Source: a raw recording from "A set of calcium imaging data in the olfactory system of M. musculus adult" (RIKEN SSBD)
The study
In vivo two-photon GCaMP imaging of the adult mouse olfactory system (sensory neurons, their axon terminals in glomeruli, mitral/tufted cells), comparing activity during nasal airflow and during odors at several dilutions.

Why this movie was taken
It is one trial of a concentration series in a living, tracheotomized mouse, which also includes a blank and other dilutions of octylamine and 'Pna' (probably phenethylamine). Here the label reads octylamine 1:300. GCaMP3 (brighter when calcium rises) is in mitral/tufted cells, inferred to be dendrites in glomeruli. Artificial sniffing is inferred, one cycle per 0.6 s. Odor times are unknown. Both panels show the same 509 x 24 µm strip. Top: fluorescence in gray, lightly smoothed. Bottom: dF/F against the mean of 37-42 s, blurred by 4 µm: black no change, red +30%, yellow +80%, white +150% or more, blue -25%, cyan -50%. Frames are 0.106 s apart, each the mean of 3 scans, covering 37.0 to 76.9 s of a 77 s recording. Motion and bleaching are not corrected and detector offset is not subtracted. No clock or breathing trace is given.

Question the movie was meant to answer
Does mitral/tufted calcium change during this odor trial, and if so where along the strip, when, in which direction, and with any rhythm matching the sniff cycle?

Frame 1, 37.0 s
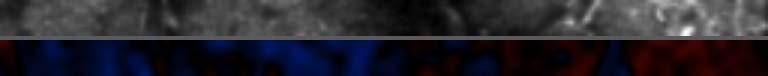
Mitral and tufted cells, the output neurons of the olfactory bulb, are close to rest here, with their calcium varying slightly from place to place. Each typically sends an apical dendrite into one glomerulus, where it branches into a tuft and receives glutamate from sensory axons that share one odorant receptor. Local interneurons, including periglomerular and short-axon cells, can inhibit both the axon terminals and the tufts. GCaMP3 therefore reports the balance of excitation and inhibition, slowed by the sensor. In this strip, broad, finely textured patches are probably glomerular tufts; the dim gaps may be borders or vessels. Brighter threads and spots at one end look like dendrites or small somata, though resting brightness also reflects expression and depth.

The trial asks whether octylamine adds to, suppresses or retimes this activity. Airflow alone can drive sensory neurons, in part mechanically, so a 0.6 s rhythm might exist before odor arrives.

Now the bright-process end sits slightly above its own 37-42 s mean, while the patches toward the other end sit slightly below theirs. These small, opposite deviations could be different sniff phases, spontaneous activity, noise or tissue movement; one frame cannot separate them, and no strong odor response is evident.

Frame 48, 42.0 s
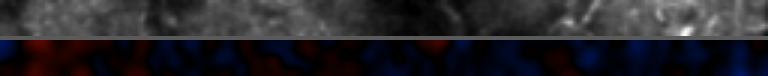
The mitral and tufted tufts are driven once per sniff before any odor response is seen. Their calcium rises and falls every 0.60 s, by about ±8% in the middle patch, ±5% in the bright-process end and ±4% in the outermost tuft, with no sustained rise or fall. Within each cycle the outermost tuft peaks first, the middle patch about 0.07 s later and the bright-process end about 0.24 s after the outermost, so the populations lag one another rather than simply reversing.

In other work, airflow alone locks sensory axons and mitral/tufted cells to the sniff, partly through mechanosensation [PMC7378796]. Different receptor sensitivity and local inhibition could therefore set these lags, probably without odor.

Because the mouse is tracheotomized, its own breathing need not follow this rhythm. The fine processes move sideways by about 0.1 µm or less with each cycle, so tissue movement explains the swings poorly, although focus was not measured. Because the baseline averages this interval, a dip need not mean inhibition.

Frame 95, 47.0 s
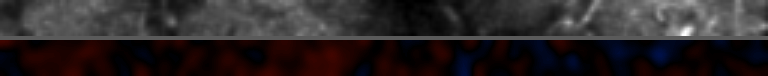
The tufts keep the same sniff-driven rhythm, with no added calcium change, so there is still no sign of an odor response. The 0.60 s period and the order of peaks are unchanged: outermost tuft first, middle patch about 0.07 s later, bright-process end last.

The middle patch does not act as one unit. Its inner part swings by about ±7%, while the part next to the outermost tuft swings by only about ±2%. That step suggests two glomeruli with different sensory input, already distinguishable before odor. The inner part's lag explains why it can dip while the outermost tuft is near its mean, as at 43.7 and 46.1 s.

At 47.0 s the outermost tuft and inner part are mildly raised, by about 3-4%, as expected near their preferred phases. Averaged over whole sniffs, all regions sit within a few percent of rest, slightly lower than at 37-42 s.

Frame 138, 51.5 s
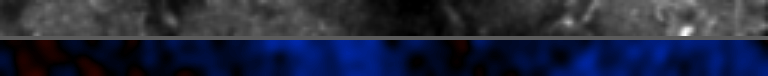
The mitral and tufted tufts keep their sniff rhythm while their average calcium signal slides slightly down. Over whole sniffs the middle patch's inner part averages about 5% below its 37-42 s mean and the bright-process end about 3% below; the outermost tuft barely changes. The blank trial shows a similar decline of these two regions without odor, so odor suppression is not needed. Weakening airflow drive, adaptation, bleaching or slow focus drift could each contribute, and they need not affect every tuft equally.

The larger dips are mainly sniff phase. The inner part is low at 48.5, 50.8 and 51.5 s, when its trough is due, and near its mean at 49.3 s. At 51.5 s it is about 11% low and the bright-process end about 9% low, while the outermost tuft, which peaks first, is already back at its mean. The relative timing is unchanged, so airflow is probably still pacing all three.

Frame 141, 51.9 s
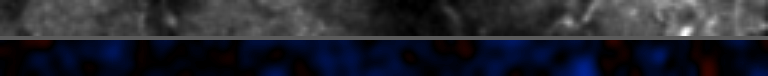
The mitral and tufted tufts climb out of an ordinary sniff trough in about half a cycle, each at its own time. The outermost tuft is highest at 51.6 s and slipping by 51.9 s. The middle patch's inner part rises from about -11% to near its mean by 51.6-51.7 s, then dips. The bright-process end stays about 9% low at 51.6 s and is nearly back by 51.9 s. This order repeats in the preceding cycles, with the outermost tuft leading the bright-process end by about 0.24 s, so the low point at 51.5 s does not indicate suppression.

Different airflow sensitivity, receptor input and local inhibition could set such lags. The inner part's 10% rebound in about 0.1 s is typical of its cycle, and the fine processes show no matching sideways jump. A dip along one oblique process at the bright-process end belongs to a slower decline, which the blank also shows, so it need not be an odor effect. No sustained response appears.

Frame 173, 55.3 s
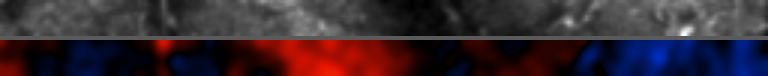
The mitral and tufted tuft in the middle patch's inner part is excited abruptly by what is probably the arriving odor. After ordinary sniff peaks that only reach its mean, its calcium jumps to about +13% at 55.1 s and about +25% by 55.2-55.3 s. The blank has no such rise, whereas the other odor trials respond at the same time, within about 0.1 s. Octylamine has therefore probably reached sensory neurons feeding this glomerulus, whose glutamate, perhaps amplified by external tufted cells, excites the tuft.

The response is selective. The thin process between the patches and the dim tissue beside the bright-process end begin to rise at the same moment, while the outermost tuft and the middle patch's outer part stay near baseline. The thin process brightens in place and does so in the other odor trials but not in the blank, so dendritic calcium fits better than movement. The rise in the dim gap may be scattered light.

The bright-process end is about 8% low, still close to its sniff trough, so inhibition is not established.

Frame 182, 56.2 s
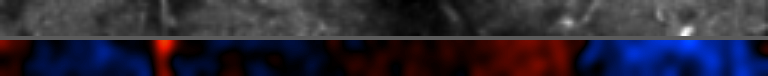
The odor-driven tuft gives a strong first pulse and a weak second one. In the middle patch's inner part, calcium averages about +27% at 55.4 s, falls to about +4% by 55.7-55.8 s, reaches only +11% at 55.9 s, and is back at baseline by 56.2 s. Even this trough lies above the -10 to -14% troughs just before onset, so some excitation remains. Rapid local inhibition, adaptation or reduced transmitter release could weaken the second pulse.

The dim tissue beside the bright-process end rises to about +10% and stays there, and the thin process to about +15-20%, so slower excitation accompanies the pulses. Both changes began at the probable odor onset and are absent from the blank at this time.

The bright-process end sinks from about -5% at 55.6 s to -14% at 56.2 s and nearly loses its rhythm. The blank also falls at this moment, so switching of the air stream could cause part of the drop; it should not all be assigned to octylamine.

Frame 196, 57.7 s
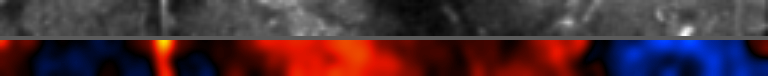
The tuft in the middle patch's inner part now receives a strong pulse in every sniff. Its calcium averages +28% at 56.4-56.5 s, +31% at 57.1 s and +32% at 57.7 s, one cycle apart and in nearly the same phase as before odor. The troughs between them stay near +10%, well above the pre-odor troughs, so the earlier weak pulse was not a lasting decline. Sniff-locked glutamate release probably sits on a raised floor of continuing excitation and slow GCaMP3 signal.

The bright-process end stays about 15% low, and its sniff swing shrinks from about ±4% to ±0.4%. The blank is about as low but keeps swings of almost ±4%, so the drop itself may come from an air-stream change, while the near-loss of rhythm points to octylamine acting through inhibition or reduced input. The outermost tuft's swing also weakens, to about ±1%.

The dim tuft beside the bright-process end stays about 10% up, and the thin process brightens to about +30% in place, consistent with sustained dendritic excitation.

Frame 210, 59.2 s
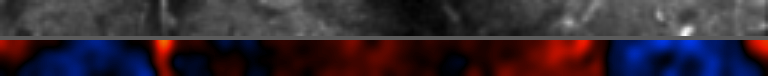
The tuft in the middle patch's inner part remains driven once per sniff at nearly constant strength. Its calcium averages +32% at 57.7 s and +27% at 58.2 and 58.9 s, falling to +6-10% between pulses. Those troughs are still about 15-20 percentage points above the pre-odor troughs, so a tonic excitation persists, easing only slightly. Falls over 0.2-0.3 s are plausible for GCaMP3, whose transients decayed in about 0.2 s in beating heart cells [PMC4630588], so focus shifts are not required.

The bright-process end is still low but creeps up from about -14% to -10%, with almost no sniff rhythm. At the same time the extreme edge of that end rises from slightly below baseline to about +10%, and the border with the dim tuft also strengthens. A slow excitation is probably beginning there, although focus drift remains possible.

The outermost tuft is about 5% low and its swings have almost disappeared. A similar low level occurs in the blank, but with a clear rhythm, so the lost timing is the better candidate for an odor effect.

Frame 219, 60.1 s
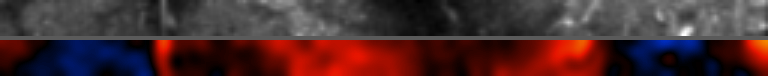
The middle patch's inner tuft is still driven once per sniff. Its calcium averages +26% at 59.5 s, falls to +6% by 59.8 s and returns to +24% by 60.0-60.1 s. Peaks 0.6 s apart and of similar size argue against rapidly fading drive; each sniff probably delivers a fresh pulse of glutamate.

The bright-process end is recovering gradually rather than abruptly, from about -10% at 59.2 s to -2% at 60.1 s. At this time the blank still sits about 15% low, so the recovery is probably a delayed excitation or an easing of inhibition linked to octylamine. It starts at the extreme edge, which climbs from about +10 to +26%, and near the border with the dim tuft. The spread from these edges suggests separately activated dendrites, though focus drift cannot be excluded.

The middle patch's outer part also begins a small climb near 59.7 s. The outermost tuft remains about 5% low with almost no rhythm.

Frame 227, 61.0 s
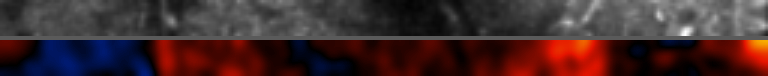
The middle patch's inner tuft completes another sniff-driven pulse, now slightly smaller. Its calcium falls from the +24% peak near 60.1 s to about +5% at 60.4 s, climbs to +20% at 60.7 s and is near baseline by 61.0 s. With 59.5 s, these are three peaks 0.6 s apart, fitting one burst of glutamate per sniff whose strength is easing gradually, perhaps through receptor adaptation or presynaptic inhibition.

The middle patch's outer part rises from about +5 to +12% without following these pulses. It had started to climb shortly before, so this is probably a slow response of a separate tuft rather than one with a later sniff phase.

The bright-process end reaches about +5% at 60.9-61.0 s, continuing its recovery while the blank remains low. Its extreme edge reaches about +33%, so slow excitation is spreading through that end. The dim tuft stays raised; the outermost tuft stays about 6% low with its rhythm nearly gone.

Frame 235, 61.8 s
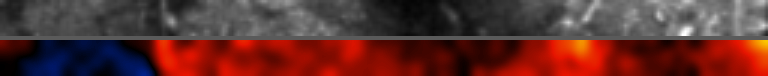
The bright-process end and the middle patch's outer part now climb together, while the inner tuft keeps pulsing. The bright-process end rises from about +1% to +14%, its sniff swings returning on the rise, and the outer part climbs from about +11 to +21% with little rhythm. The excitation builds over seconds, much slower than GCaMP3 alone, and is absent from the blank, so octylamine has probably recruited a slow circuit process such as persistent tufted-cell firing or release from inhibition.

The inner tuft's calcium is at baseline at 61.1 s, jumps to about +21% by 61.3 s, declines to +5% by 61.6 s and returns to +20% at 61.8 s. These equal peaks continue the one-pulse-per-sniff drive; one slightly higher trough does not show renewed buildup.

The outermost tuft remains about 5% low with hardly any swing, so the broad brightening is not uniform. Processes brighten in place, which favors dendritic calcium, though an axial focus contribution remains possible.

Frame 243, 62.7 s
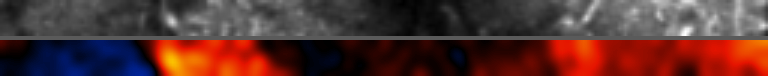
The middle patch now divides clearly into two mitral and tufted compartments. Its inner part peaks at +20% at 61.8 s, falls to about -2% by 62.3 s, and regains only +10% at 62.5 s, half the earlier pulse. Odor drive has probably just stopped: other odor trials weaken here at nearly the same time, and the blank's low spell at the bright-process end finishes at about 62 s, as if the air stream switched back. The sniff rhythm continues without the extra odor excitation.

The outer part instead climbs from about +21 to +36%, reaching +60-70% around a compact bright spot at its edge, where a dim baseline exaggerates dF/F. That spot was already faintly visible before odor. The sharp, stable boundary and different dynamics support separate glomeruli.

The bright-process end stays above its mean, cresting at about +26% at 62.0 s and +21% at 62.7 s, so sniff-linked excitation has returned there on a raised plateau. The outermost tuft stays low.

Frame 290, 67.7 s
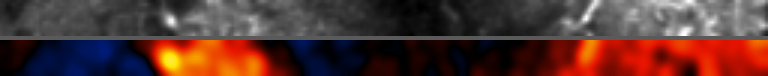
The mitral and tufted cells now hold a sustained, glomerulus-specific rise. In the middle patch's outer part, calcium climbs to an average of about +58% by 66-67 s, and to about +115% around its bright spot, then eases. Its sniff swing is only about ±2% and GCaMP3 signal can fall within a few tenths of a second, so summed sniff pulses explain the plateau poorly. Persistent dendritic activity or a slow response outlasting the odor is likelier; odor-specific mitral/tufted signals lasting several seconds after odor are known [PMC13066794].

The inner part returns to roughly its pre-odor swing, about ±8%, with peaks growing from about +7 to +19%. Airflow drive is therefore intact, while the extra odor excitation has largely gone.

The bright-process end, low during the probable odor period, averages about +25% after 64 s and swings by about ±7%, more than before odor. Release from inhibition could produce such a post-odor reversal. The dim tuft fades, and the outermost tuft stays about 5% low with very small swings. Processes keep their positions, but slow focus drift is not fully excluded.

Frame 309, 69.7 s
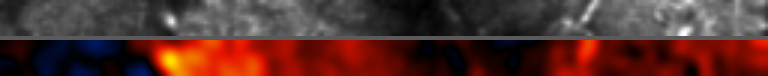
Two timescales of mitral and tufted activity now separate: a sniff rhythm and a slower plateau that is easing in part of the strip. The middle patch's inner part peaks at about +15-17% at 68.0, 68.5, 69.0 and 69.7 s and falls to about baseline at 67.7, 68.2, 68.8 and 69.5 s. Its phase and swing are close to those before odor, so airflow probably supplies this rhythm.

The bright-process end peaks about 0.25 s after the inner part, nearly in antiphase, swinging between about +12-17% and +27-31%. This lag is somewhat longer than the 0.18 s before odor. Different input timing and local inhibition could set it. Its low value at 69.7 s is a sniff trough on the plateau rather than loss of excitation. The fine processes do not move sideways with the rhythm.

The outer part drifts down from about +45 to +37%, hardly following the sniffs, perhaps through adaptation or fading post-odor activity. The outermost tuft is slightly low but regains a faint rhythm.

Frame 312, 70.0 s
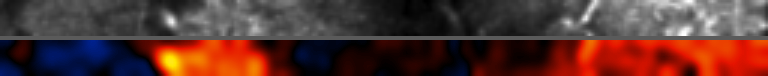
The mitral and tufted cells pass through half of one sniff, and the two rhythmic populations exchange places. In the middle patch's inner part, calcium falls stepwise from about +17% at 69.7 s to baseline at 70.0 s, about one cycle after its last trough. This fall suits waning glutamate drive, probably helped by local inhibition. Because the baseline averages sniff phases, a small undershoot need not mean suppression.

The bright-process end meanwhile climbs across most of its width from about +12 to +29%, continuing its swing on a raised plateau. The outermost tuft sinks by a few percent with the inner part, so it keeps a small rhythm in nearly that phase.

The outer part stays near +37-40% between these opposite swings. That argues against uniform movement or brightness change, and suggests that its sustained activity is only weakly locked to the sniff, though slow focus drift remains possible.

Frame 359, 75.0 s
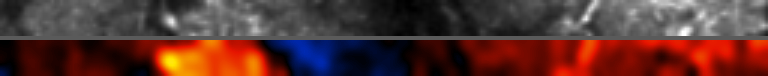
Nasal airflow probably stops at about 70.1 s, and the mitral and tufted cells lose their sniff rhythm everywhere. In the middle patch's inner part, calcium falls to about -21% by 70.9 s with no further pulses, then recovers to about -8% by 75.0 s. The blank and other odor trials lose their rhythm at the same moment, so withdrawal of airflow drive explains the stop better than odor adaptation or inhibition.

The blank also reveals which activity does not depend on continuing airflow here. Without odor, the bright-process end falls by about 15 percentage points when the rhythm stops; here it instead climbs from about +29 to +43% near 72 s, then eases to +20%. The outer part likewise strengthens to about +50% before easing to +42%. Both therefore hold excitation that survives loss of sniff drive, perhaps persistent firing, lingering odor or release from rhythmic inhibition.

The outermost tuft rises from about -8 to +6%, and the dim tuft also rises. Both rise in the blank too, so this slow recovery is a response to stopped airflow, not octylamine.

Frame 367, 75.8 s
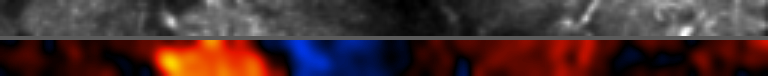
The mitral and tufted cells at the bright-process end are losing their plateau. Their calcium falls from about +20% at 75.0 s to +4% by 75.8 s, with a short pause at 75.4-75.5 s. No sniff rhythm remains, so this is not a trough; the excitation that outlasted the airflow is probably waning.

The middle patch's inner part shows no pulse over more than one former sniff period and slips from about -8 to -12%. Continued absence of airflow drive explains this, since the blank's same region also stays low after its rhythm stops, with some inhibition possible.

The outer part hardly changes, at about +40%. About 5 s after the last sniff pulse, leftover GCaMP3 signal should have faded, so summed sniff responses cannot hold this plateau. Persistent firing or lingering odor fits better, with focus drift a lesser alternative because its bright spot keeps its place. The outermost tuft remains slightly raised, at about +4%.

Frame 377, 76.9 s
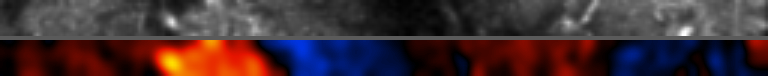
The mitral and tufted cells end the recording without sniff drive, in a slow and uneven state. In the middle patch's inner part, calcium stays about 12% low on average, near -20% in its lowest areas, with no pulse. The outer part still holds about +35%, with about +65-75% around its spot, although it has eased, so excitation outlasts the rhythm by about 7 s. Persistent firing, lingering odor or focus drift remain possible; the last is weaker because structures hold their places.

The bright-process end lingers at about +5-8% until 76.4 s, then slides to about -5% by 76.9 s. This fall takes about half a second and continues the loss of its plateau, so withdrawn excitation fits without a sudden shift. The oblique process beside it dims too. The outermost tuft rises to about +8-10%, in the direction seen after airflow stops in the blank.

The inner tuft's pulses and the two plateaus are absent from the blank and begin at the odor time shared by other trials or follow it, so octylamine probably caused them. The final loss of rhythm occurs in every trial and reflects airflow.

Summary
Mitral and tufted cells send dendritic tufts into glomeruli, where sensory axons excite them and local interneurons restrain them; GCaMP3 reports the slowed balance. From the start the tufts swing every 0.60 s: the outermost tuft peaks first, the middle patch's inner part 0.07 s later and the bright-process end last, at about 0.24 s. At 55.1 s the inner part is abruptly excited and then pulses with nearly every sniff, to about +25-32%, until about 62 s. Meanwhile the bright-process end falls about 15% below baseline and, like the outermost tuft, nearly loses its rhythm. The bright-process end recovers, passing its mean near 61 s, and forms a rhythmic plateau of about +25%. The middle patch's outer part climbs slowly from about 60 s to an average near +58%, and about +115% at its spot, by 66-67 s, and stays raised. At about 70.1 s all rhythm stops: the inner part drops about 20% below baseline, while the two plateaus briefly strengthen. The bright-process end later loses its plateau and the outermost tuft recovers.

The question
Yes, calcium changes, in different places, directions and times. The rhythm matches the 0.60 s sniff from 37 to 70 s in the inner part and in most tufts before odor; the blank has it too, so airflow drives it. The odor probably arrives at 55.1 s and ends near 62 s, times inferred from changes shared across trials. The inner part's added pulses, the thin process and the dim tuft's first rise share the odor onset and are absent from the blank then, so octylamine is their likely cause. The outer part's plateau also appears at octylamine 1:900, later, and only weakly and late in the blank. The bright-process end's fall is not odor-specific, because the blank shows a similar one; its near-loss of rhythm and later plateau are better candidates. The stop at 70.1 s and the outermost tuft's late rise occur in the blank and probably reflect airflow stopping. One trial per condition, no valve or flow trace and unmeasured focus limit certainty.

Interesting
1. Neighboring compartments share a sharp border but behave differently. Before odor the inner part swings by about ±7% and the outer part by about ±2%; later the inner part pulses while the outer part holds a plateau for 7 s after airflow stops. They are probably separate glomeruli, one following each sniff and one firing persistently. Summed GCaMP3 signal is too short to explain this. Repeat trials with timed odor and airflow would test it.

2. Octylamine changes the strength of the rhythm more than its timing. The inner part keeps its phase before, during and after odor, whereas the outermost tuft and bright-process end nearly lose theirs. In the blank both keep a clear, though smaller, rhythm. Inhibition or reduced input could cause this. The bright-process end is then raised after the odor; in other work, mitral/tufted dendrites show post-odor activity opposite to the odor response, perhaps by release from inhibition [PMC13066794]. Confidence is moderate; varying sniff frequency and blocking local inhibition would test it.

3. The thin process between the patches brightens at odor onset and the neighboring compact spot seconds later. Both are faintly visible at the start and keep their places, as does the oblique process bordering the bright-process end, whose visibility follows calcium nearby. Sideways drift is only about 1 µm or less in the well-tracked regions. Dendrites of differently timed cells therefore explain these changes better than displacement. A calcium-insensitive red marker would settle any focus contribution.

